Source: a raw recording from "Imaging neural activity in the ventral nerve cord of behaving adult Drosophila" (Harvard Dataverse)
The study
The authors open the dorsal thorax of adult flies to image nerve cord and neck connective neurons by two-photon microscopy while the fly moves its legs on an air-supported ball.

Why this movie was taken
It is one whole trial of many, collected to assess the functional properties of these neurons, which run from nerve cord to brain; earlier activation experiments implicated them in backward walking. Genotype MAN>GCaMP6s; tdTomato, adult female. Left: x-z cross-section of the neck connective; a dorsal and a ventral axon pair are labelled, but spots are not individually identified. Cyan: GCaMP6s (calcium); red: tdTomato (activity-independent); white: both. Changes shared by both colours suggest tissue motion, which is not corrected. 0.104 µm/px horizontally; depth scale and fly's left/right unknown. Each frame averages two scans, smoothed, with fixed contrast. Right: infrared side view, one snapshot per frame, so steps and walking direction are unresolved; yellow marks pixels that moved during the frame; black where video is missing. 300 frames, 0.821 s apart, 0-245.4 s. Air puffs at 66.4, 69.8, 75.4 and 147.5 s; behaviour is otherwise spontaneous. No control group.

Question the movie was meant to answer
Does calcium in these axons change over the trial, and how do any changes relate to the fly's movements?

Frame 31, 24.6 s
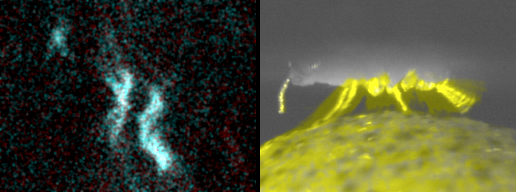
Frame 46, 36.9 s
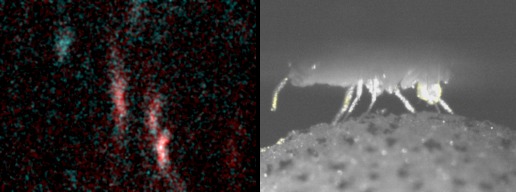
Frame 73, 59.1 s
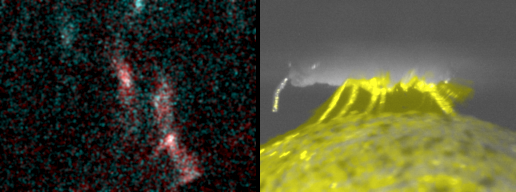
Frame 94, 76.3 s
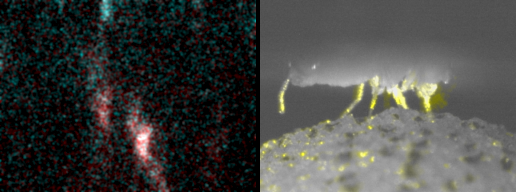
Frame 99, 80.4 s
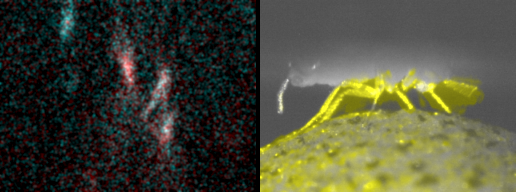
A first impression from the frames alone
Large bursts follow only a few walking restarts. Seen: four joint bursts (24.6, 49.2, 114.9 and 213.4 s) all begin during walking, about 1 to 2.5 s after a restart. Most of about twenty restarts, and equally vigorous walking without a burst (for example 59.1, 78.8 and 229.0 s), leave tdTomato dominant. Inference: a gate other than onset or vigour selects these bouts. It could be direction, pushing, an internal state or a failed attempt to move the ball. Walking direction is unresolved, so none of these can be chosen.

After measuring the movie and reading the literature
Nerve bursts may mark pushes, not ordinary walking
In one fly, two paired nerve fibres running from nerve cord to brain burst strongly together in only two to four of 26 walking bouts, which fits (but does not itself prove) the published finding that they report pushing down on the ball rather than walking.

The test that would decide what selects these bursts, pushing and direction scored from full-rate video and ball sensors, could not be run. What follows is what this trial can show.

The fly restarts walking about 26 times, and four restarts are followed by a joint burst in the two bright axons. Two bursts, at 24.6 and 114.9 s, survive all 14 ways I measured them. The burst at 213.4 s survives 9, and that at 49.2 s only 4; in the latter tdTomato also rises. Both axons rise together (r=0.84). For the two strong events calcium, not motion, is the only reasonable reading. The link to restarts is weak: so much walking lies near a restart that four of four has a chance of 0.016-0.047.

Walking alone does not drive the signal. The named comparison bouts are quiet, as are two of six long walks here. One long walk in fly 4 and one in fly 2 trial 1831 are also dim, but none of five in fly 2 trial 1810, where 14 of 24 restarts show a rise. 'Only a few restarts' thus describes this trial.

What distinguishes the burst bouts remains unproven. Leg, ball and streak measures do not separate them. A hanging appendage at the rear swings just before all four bursts, and its motion leads the ratio even with the bursts removed (rho 0.36, 0 of 270 shifts). But 6 of 13 swings lack a rise, 4 of 19 other restarts have comparable swings, the measure was exploratory and it has no counterpart in the other trials' frames I inspected. It suggests a jolt and does not show a push.

The source paper supplies the likely answer: dorsal pair events occur when flies extend all six legs and push on the ball. A later study agrees, with backward walking also encoded. In fly 4, frames with bright dorsal axons show spread legs while sampled sustained walking is dim, though I chose these frames knowing the signal, and fly 2 has a spread-leg frame with weak signal. I put pushing at 65%; backward steps and an internal gate are not excluded.

The reader's claim that something other than onset or vigour matters is supported here, weakly for vigour elsewhere because bout length predicts peak in fly 2. The reader already listed pushing. Nothing clearly new remains beyond a restart count in one trial and an untested jolt lead.

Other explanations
1. Backward-walking episodes (13%). For: MANs encode backward walking as well as pushing. Against: the source paper links dMAN events to bimodal anterior-posterior rotation and backward walking to MDNs. Direction is not resolved here.
2. Internal state or arousal without a specific movement (10%). For: burst and non-burst restarts look alike in four of the five movement measures, and the fifth, the swing, does not separate them on its 4-frame mean (p=0.20). Against: swing maximum differs (p=0.008, exploratory); puffs evoke no burst.
3. Amount of movement or bout length (7%). For: bout duration correlates with peak in both fly 2 trials (rho 0.63 and 0.53). Against: rho 0.14 here and 0.06 in fly 4; leg and ball motion about zero here.
4. Tissue motion, focus or display effect (under 2% for 24.6 and 114.9 s; perhaps 15% for 49.2 s, where red rises too). Against: moving and fixed masks agree, green doubles and decays over frames.
5. Restart timing coincidental: chance 0.016-0.047. It can be true together with explanations 1 to 3.

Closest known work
Nearest: PMC6197219 (opened). Same dataset, cells and sparse joint events, with pushing as the associated behaviour. Differs: event averages, no restart-by-restart count.
PMC10076225 (opened, passages): pushing classified explicitly; MANs encode pushing and backward walking prominently, forward walking more weakly, noting that forward walking often co-occurs with pushing. Differs: state averages, no restart timing in the passages read.
PMC11446846 (opened, passages): ascending brake neurons for halting; different cells.
PMC7710706 and PMC9411199 (abstracts only): MDN circuit; long-term nerve cord imaging.
Left as new: only the restart count in one trial and the exploratory jolt lead.

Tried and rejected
Ball-tint strength and streak orientation as speed or direction: no relation surviving multiple tests here (orientation rho 0.13, p=0.03 at lag 1). In fly 4, however, orientation correlates positively (0.25-0.30) and ball tint negatively (down to -0.40), and fly 4 and fly 2 trial 1831 show negative correlation with leg motion. Snapshot sharpness as speed and ball edge as push depth: nothing here; sharpness correlates positively in fly 4 (up to 0.29). Prior rest: burst restarts follow 3-5 still frames, within the range of others. The same left-edge window in the other movies gives negative correlations (-0.28, -0.17, -0.48 at lag 1); no comparable hanging appendage is seen there in the frames inspected from trials 1831 and 1617, so the swing measure has no replicate and these values are not a fair test.
Processing: frames are means of two scans, smoothed, at fixed contrast, with gamma 0.75. Averaging can blur axons and shorten or merge events but cannot make green rise without red. Gamma and mask do decide whether 49.2 and 213.4 s count as large. One behaviour snapshot per frame, plus a tint that saturates during walking, could hide differences in speed, direction and force between bouts. One trial of about ten per fly is an excerpt, so the rate of bursts is not a property of the fly or cell type.

